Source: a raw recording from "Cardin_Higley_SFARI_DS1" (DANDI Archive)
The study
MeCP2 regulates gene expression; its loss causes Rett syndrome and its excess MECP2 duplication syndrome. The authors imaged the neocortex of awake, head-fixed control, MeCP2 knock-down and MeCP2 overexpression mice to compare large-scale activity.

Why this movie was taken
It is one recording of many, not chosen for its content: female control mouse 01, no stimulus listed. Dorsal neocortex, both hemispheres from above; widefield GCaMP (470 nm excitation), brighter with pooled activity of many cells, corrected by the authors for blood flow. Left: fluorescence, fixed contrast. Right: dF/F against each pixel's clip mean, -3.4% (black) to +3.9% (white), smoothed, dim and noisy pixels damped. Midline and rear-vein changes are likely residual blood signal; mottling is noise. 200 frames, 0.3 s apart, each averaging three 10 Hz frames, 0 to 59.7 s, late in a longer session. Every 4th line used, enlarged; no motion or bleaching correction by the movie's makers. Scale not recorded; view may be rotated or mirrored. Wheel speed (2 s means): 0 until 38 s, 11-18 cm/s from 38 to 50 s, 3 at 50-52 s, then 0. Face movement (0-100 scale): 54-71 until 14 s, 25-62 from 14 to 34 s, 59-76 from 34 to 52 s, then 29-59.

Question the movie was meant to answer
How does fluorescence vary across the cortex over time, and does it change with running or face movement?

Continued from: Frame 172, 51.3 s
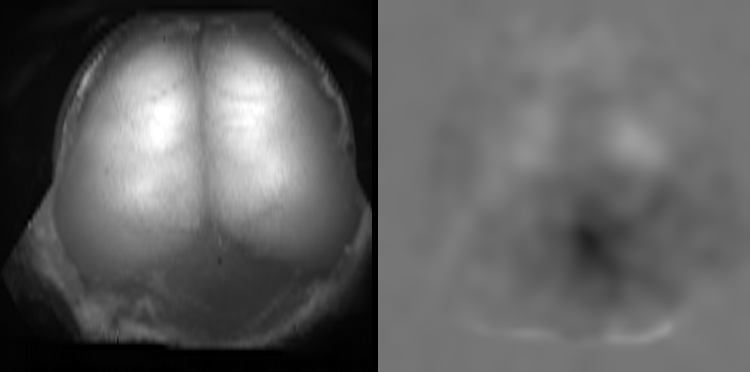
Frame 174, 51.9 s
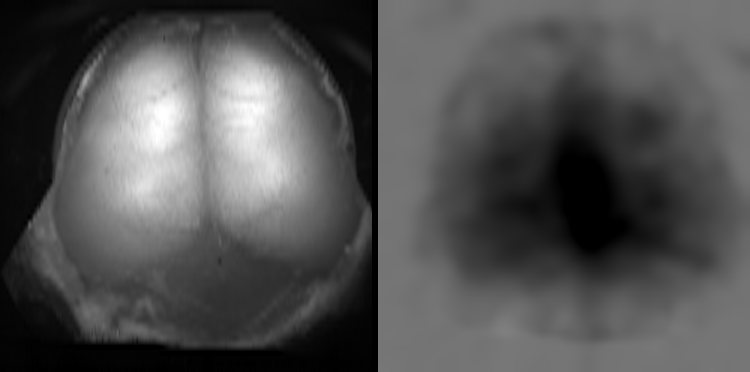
The cortex sinks into its deepest sheet-wide low so far as the run ends, and the limb areas lose their last lead. At 51.6 s the probable limb sensorimotor patches persist only as remnants slightly below average, while medial and rear cortex is already 1-2% down. By 51.9 s both hemispheres lie roughly 2-3% below average centrally and toward the rear, including the former patch sites, while frontal, probably motor, cortex is down only about 0.5%.

Spiking probably drops across many areas as stepping feedback and arousal drive are withdrawn, and calcium clearance follows. The wheel bin averages only 3 cm/s, but the face bin is still active, so the low cannot simply reflect a quiet face.

The midline and a rear venous branch darken most, beyond -3.4% at the midline, so imperfectly corrected blood absorption probably deepens the low. Haemodynamic absorption does contaminate widefield fluorescence (PMC5003860), and running is followed by raised blood content in active cortex in other mice (PMC10592480). The cortex keeps falling for several steps, so the drop at 51.3 s began a sustained decline rather than a one-step artefact.

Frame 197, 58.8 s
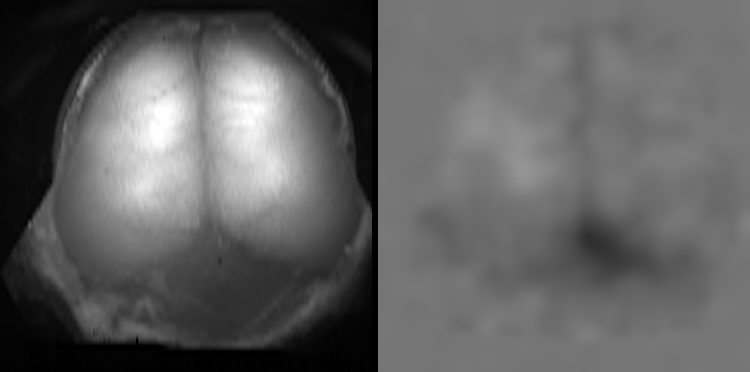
The cortex undershoots after the run, most deeply in its limb areas, before returning to its clip average. From 52.2 s paired central patches, where limb sensorimotor areas led during running, sit nearly 3% below average; they reach the scale's floor at -3.4% by 53.1 s, and at 54.0-54.3 s the low deepens across both hemispheres, so 51.9 s was not its trough. Frontal, probably motor, cortex is spared most, at about 1% below.

Most areas partly recover by 55.5 s, but the patches deepen again to about -2.5% at 57.6 s, then reach average by 58.8 s, slightly above in one hemisphere. The mouse is still and its face calm until 58 s, so lost stepping feedback and falling arousal might start the low but cannot alone set its level.

Adaptation or local inhibition after sustained drive could suppress limb-area spiking. Delayed, imperfectly corrected blood flow to recently active cortex could produce the same paired dip. The rear midline and one venous branch remain about 2% low as cortex recovers, showing that residual blood signal can separate from the sheet.

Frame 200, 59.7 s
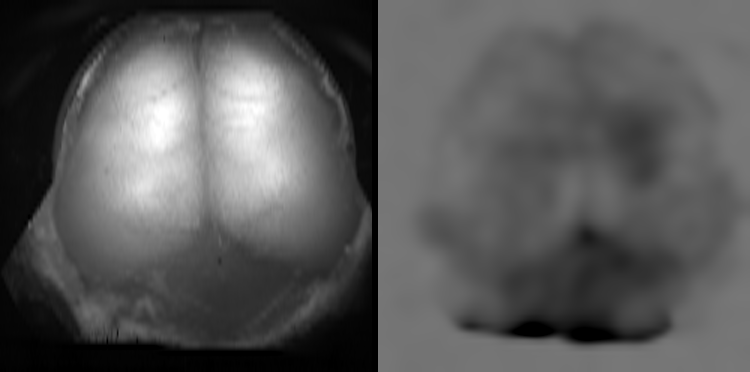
The cortex slips back into a shared low while the mouse is still, so the return to average at 58.8 s was only momentary. Most of both hemispheres falls to about 1% below average by 59.1 s. By 59.4 s paired central patches, probably sensorimotor, are deepest, at roughly 2.3% and 1.7% below. Reduced spiking and calcium clearance probably contribute, although the last facial bin, 58-60 s, is nearly as active as early in the run, so a calm face does not explain it. Tissue behind the neocortex is about 1% low and the rear midline darkens beyond -3%, so blood signal may deepen the medial low.

By 59.7 s most areas recover to about 0.5-1% below, but one central patch lags. The rear border abruptly turns dark in the same step; as before, that change is confined to the rear and the brain surface does not shift.

Across the clip, the strongest limb-area responses cluster around the single run. Shared swings also occur at rest, and the cortex tends to stand higher in 2 s bins with more facial movement, most clearly in frontal cortex before the run. One bout in one control mouse cannot establish cause or a MeCP2 effect.

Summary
GCaMP reports calcium entering spiking neurons, so the dorsal cortex appears as many areas whose pooled activity is probably coupled by callosal, thalamic and neuromodulatory input. At rest, both hemispheres swung together by about 1-2%, with a paired central burst at 6.6 s, a shared burst at 12.0 s, sheet-wide lows near 18.6, 27.0 and 28.8 s, and a rapid recovery at 19.5 s led by a frontolateral patch and peaking centrally at 19.8 s. At 36.0 s, the paired central patches, probably limb sensorimotor cortex, rose 2.5-3%, just before running registered. Rear lateral, probably visual, cortex followed at 36.9 s and a broad rise at 37.8 s, and the patches saturated the scale at 38.1 s. During the run they waxed and waned, usually with one hemisphere ahead (39.3, 40.5, 47.7 s), between sheet-wide bursts at 42.3, 45.6 and 50.4-50.7 s. The cortex then fell, with the patches at -3.4% at 53.1 s and a deep general low at 54.3 s. It returned to average at 58.8 s and ended in another low. Blood signal or imperfect correction contaminated the midline and rear throughout; the brain surface did not shift measurably sideways.

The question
Largely yes, with limits on cause. Fluorescence clearly varies across the cortex, through shared swings and through regional patterns that are usually matched but unequal between hemispheres. It changes around running: limb patches averaged about 2% above the clip mean during the run, against slightly below it before and about 2% below afterwards. Running does not hold the whole sheet high, since frontal cortex stayed near average, as in other mice (PMC10592480). Face movement has a moderate link: over 2 s bins its correlation with the whole sheet is 0.59. Before the run it is 0.37 for the sheet and 0.67 for frontal cortex. Large swings still occur within active and calm bins (6.6, 12.0, 59.4 s). Two other control clips, one of them from this mouse, also show higher activity with running and face movement. Sheet-wide bursts during the run rise and fall with the contaminated midline, whereas the limb patches' excess over the sheet does not. One run and 2 s averages prevent conclusions about cause, and one control mouse cannot test MeCP2.

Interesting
1. The paired central patches rise at 35.7-36.0 s, before the 38 s running bin, but a weaker rise at 6.6 s led to no run. In another session of this mouse they also rose about 4 s before the first bin with running. This could be postural adjustment, startle, arousal or motor preparation. I am fairly confident of the order, but not of the cause. Align many run onsets and small limb movements with 10 Hz imaging, limb video and pupil size, then silence motor cortex.

2. One hemisphere leads at 35.7-36.6 s, the other in nearly every step of the run, and the first again at 50.7-51.0 s before the lead reverts at 51.3 s. Uneven limb use around starting and stopping could explain this. I am fairly confident of the asymmetry during running, less of the brief switch. Track each paw and compare stride phase with each patch; silence one hemisphere.

3. The patches that led during running reach the scale's floor at 53.1 s and dip again at 57.6 s. In another control mouse the same areas also fell below average after a run. Adaptation or local inhibition could follow sustained drive, but delayed, poorly corrected blood flow could look the same. I am confident of the dip, unsure of its origin. Record spikes there after runs, and image GFP control mice with the same correction.

